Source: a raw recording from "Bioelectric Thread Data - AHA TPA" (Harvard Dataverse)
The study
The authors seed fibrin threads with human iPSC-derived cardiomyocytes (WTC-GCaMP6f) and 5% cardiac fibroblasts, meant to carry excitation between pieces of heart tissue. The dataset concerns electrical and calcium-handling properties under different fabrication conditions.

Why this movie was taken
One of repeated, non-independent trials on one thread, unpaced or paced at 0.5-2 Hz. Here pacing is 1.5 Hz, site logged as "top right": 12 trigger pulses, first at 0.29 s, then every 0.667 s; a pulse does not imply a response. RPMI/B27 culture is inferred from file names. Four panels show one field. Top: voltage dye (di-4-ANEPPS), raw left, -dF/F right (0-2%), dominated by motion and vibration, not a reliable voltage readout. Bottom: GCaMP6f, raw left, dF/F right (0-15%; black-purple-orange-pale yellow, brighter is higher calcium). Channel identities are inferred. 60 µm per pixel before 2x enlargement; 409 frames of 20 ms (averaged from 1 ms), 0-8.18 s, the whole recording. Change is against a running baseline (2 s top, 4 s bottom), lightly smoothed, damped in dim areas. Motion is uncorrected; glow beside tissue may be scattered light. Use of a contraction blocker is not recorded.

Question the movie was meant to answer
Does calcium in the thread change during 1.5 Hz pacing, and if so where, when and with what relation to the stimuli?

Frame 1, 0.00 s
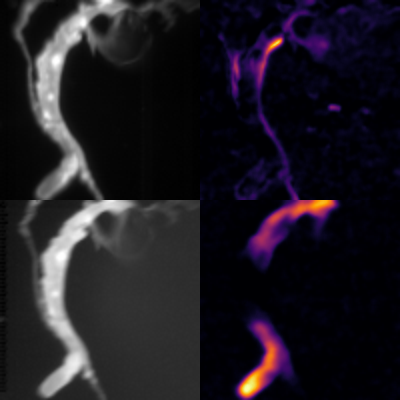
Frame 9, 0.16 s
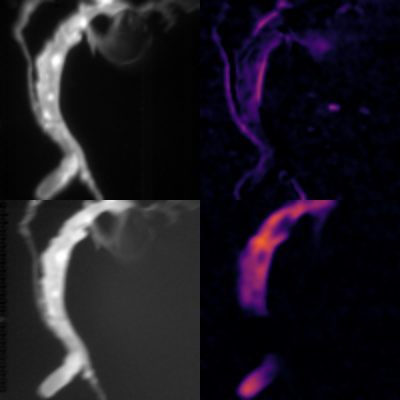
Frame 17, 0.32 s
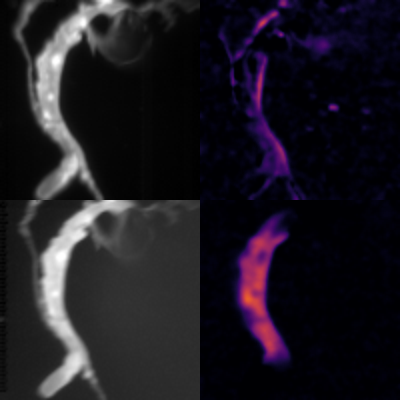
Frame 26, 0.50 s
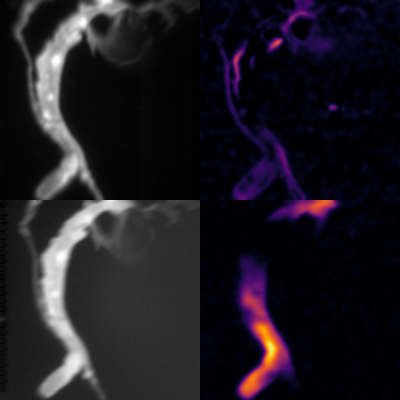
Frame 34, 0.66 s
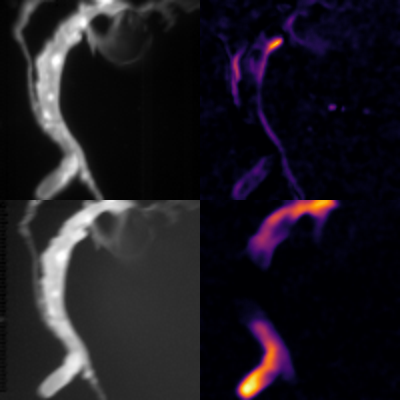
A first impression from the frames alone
The wavefront hesitates and then catches up at a fixed place, which suggests a conduction bottleneck. Frames taken at successive phases of different beats can be ordered by phase, because the beats are nearly identical. In that order (2.09, 2.79, 3.49, 4.19, 4.89, 5.59 s) the outer front advances in fairly even steps to 4.19 s. It barely moves by 4.89 s, while a tongue runs ahead on the inner margin. By 5.59 s it has jumped about twice the usual step, across the full width. A faint transverse dip in dF/F lies just below the stall (0.32, 2.33, 7.00, 7.70 s), and the mid-thread calcium maximum sits just upstream on the outer side. Inference: a weakly coupled seam or source-sink mismatch is crossed first along the inner margin, and the cells beyond are then excited almost together. The notes describe the tongue but not the stall and rebound. A place like this could be where block first appears at higher rates. Display threshold, smoothing and motion could exaggerate the step.

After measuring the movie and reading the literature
Calcium wave pauses, then jumps, at one seam
In one lab-grown heart-muscle thread, all 51 paced calcium waves that could be timed slowed at the same narrow place and then lit up the next half millimetre almost at once, for a reason the recording cannot show.

Untested first: nothing here measures coupling, depth, cell type, voltage, a wave from below or any rate above 2 Hz. The pattern is therefore shown; its cause is inferred.

By ordering stills from different beats, the first reader saw a calcium wave hesitate just above the bend and then catch up. This is confirmed. In 51 of 51 timed paced beats, across five movies of one thread at three rates, the wave is slower at the site than above it and more than twice as slow as below it. Elsewhere activation runs at about 6 ms per 60-um pixel, roughly 1 cm/s. At rows 57-59, one pixel costs 104 ms on the outer side, falling to 24 ms at the inner margin. The next half millimetre fires almost together, slightly backwards on the outer side. Single beats take 116±2 ms across the seam and 12±1 ms for the following segment. The dF/F dip is real on the outer and middle parts.

Motion is at most 0.03 pixel. Blur matters more: an even wave blurred across a 0.9 mm silent band can mimic the stall, but not with both the synchronous stretch and the strong signal just below. Blur probably sharpens the one-row jump.

The interpretation holds in part. A poorly coupled seam crossed first at the inner margin fits the grading from side to side and the late outer tissue. Three things count against a simple bottleneck. The delay is almost fully repaid: 5.8 ms/pixel outer across the whole stretch against 5.0 in the flanks, with no consistent excess in other lanes. The inner lane, barely stalled, also speeds up below, which outward spread alone does not explain. And the thread does not widen there, against a geometric source-sink mismatch. A fold in depth stays possible. No beat failed; the step shrinks at 0.5 Hz in proportion to transit by one measure and more by another. That block would start here is untested.

One lead: the only spontaneous beat in the one unpaced movie opened starts two to three pixels above the seam. Insulation or weak coupling can help pacemaker tissue drive its neighbours, and fibroblasts can cause both delay and ectopic beats. One beat, with a chance match of perhaps 10%, proves nothing.

The record does not mention this, and no source paper was found. The nearest result, simulated myofibroblast inserts (PMC5081362), shows local delay at a known insert; the nearest fibrin-thread paper gives only average velocity. This is a new case of a known kind. Deciding tests: pace from below and faster, record more spontaneous beats, and stain and depth-image the seam.

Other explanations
1. Hidden geometry: a fold, overlap or dip in depth that misstates distance (about 25%). For: net delay nearly zero; F locally lower (outer 0.64 to 0.54). Against: 80-100 ms at 6 ms/px needs about 0.8-1 mm of hidden path in a thread about 0.6 mm wide. Not testable here.

2. A distinct cell cluster, pacemaker-like or fibroblast-rich (about 15%). For: the one spontaneous beat starts there; weak signal. Against: seam upstroke in that beat is the fastest sampled near the seam (20-80% 133 ms at (57,30) against 141 ms or more at the other strong sites listed); paced seam waveforms fit a mixture of neighbours (R2 0.989 or better). Paced outer-lane rise is slightly longer at the seam (up to 152 ms against 116-138 elsewhere), which goes the other way.

3. Optical blur across a silent band, with an evenly moving wave (about 8%, raised after). A 15-row gap (0.9 mm) with sigma 2.5-4 px gives one-row steps of 86-98 ms and 97-112 ms over y52-62, so blur CAN mimic the stall. It then leaves 23-28 ms over y62-69 (data 6-8) and signal at y64 of 0.17-0.33 of that at y50, whereas the measured signal (amp/F times F) is about 0.65 outer and 1.3 mid. Gaps of 6-12 rows leave at least 28 ms over y62-69. Blur probably exaggerates the one-row figure.

4. Source-sink mismatch at a widening (about 4%). Width does not increase there (10-11 px at y55-63, 8-10 beyond).

5. Motion, threshold, averaging, or longer path round the bend (about 3% together). Motion <=0.03 px; a few px of extra path gives 10-20 ms and no one-row jump.

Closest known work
NEAREST: PMC5081362 (opened): simulated cardiomyocyte strands joined by myofibroblast inserts. Same: a conduction step at a discrete site; its introduction cites fibroblasts causing slow conduction and ectopic beats. Differs: a known insert, simulation, 71 ms needs 1.2 mm; here 80-100 ms within about 0.3 mm (blur may sharpen this) in tissue of unknown composition. Left as new: only that such a step, nearly repaid downstream, is present in this fibrin thread, and that its one spontaneous beat began there.

PMC4502285 (opened): review re-plotting Gaudesius 2003; about 30 ms across a fibroblast insert, conduction up to about 320 um; fibroblast-induced ectopy. Differs: rat strands, voltage.

PMC6610482 (opened): human iPSC atrial-like sheets with a narrow-to-wide transition; delay and block at 5-7 Hz. Differs: patterned geometry; here no widening and no block.

PMC6004416 (opened): human cardiomyocytes on fibrin microthreads, velocity from 2-3 regions (3.7 to 24 cm/s). Nearly the same construct; no local map. Here about 1 cm/s.

PMC4217357 (opened): review of discontinuous conduction and fibroblast delays.

PMC4244803 and PMC6864514, opened: insulation or reduced coupling helps pacemaker tissue drive its neighbours. Differs: sinoatrial node or engineered spheroids.

PMC10480244, PMC7884825, PMC6798176: title and abstract only.

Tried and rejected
- Motion: <=0.03 px.
- Folding artefact: present in 51 of 51 single beats; SD of the step 2-4 ms at 1.5 Hz, 7-9 ms at 1.3 Hz.
- Metric artefact: three timing measures agree in sign, with smaller size for 50% upstroke and phase.
- Blur with gaps of 0-15 rows: stall can be mimicked by a wide gap, but not together with the synchronous stretch and the strong signal at y64.
- Widening at the seam: none.
- Selective rate-dependence: undecided.
- Unpaced outer-lane max-slope times are noisy, so t50 on 3x3 pixels was used. A few early t20 values at the upper arm are noise. First-onset times tie over y56-60, x27-29, slightly outer of the t50 focus.

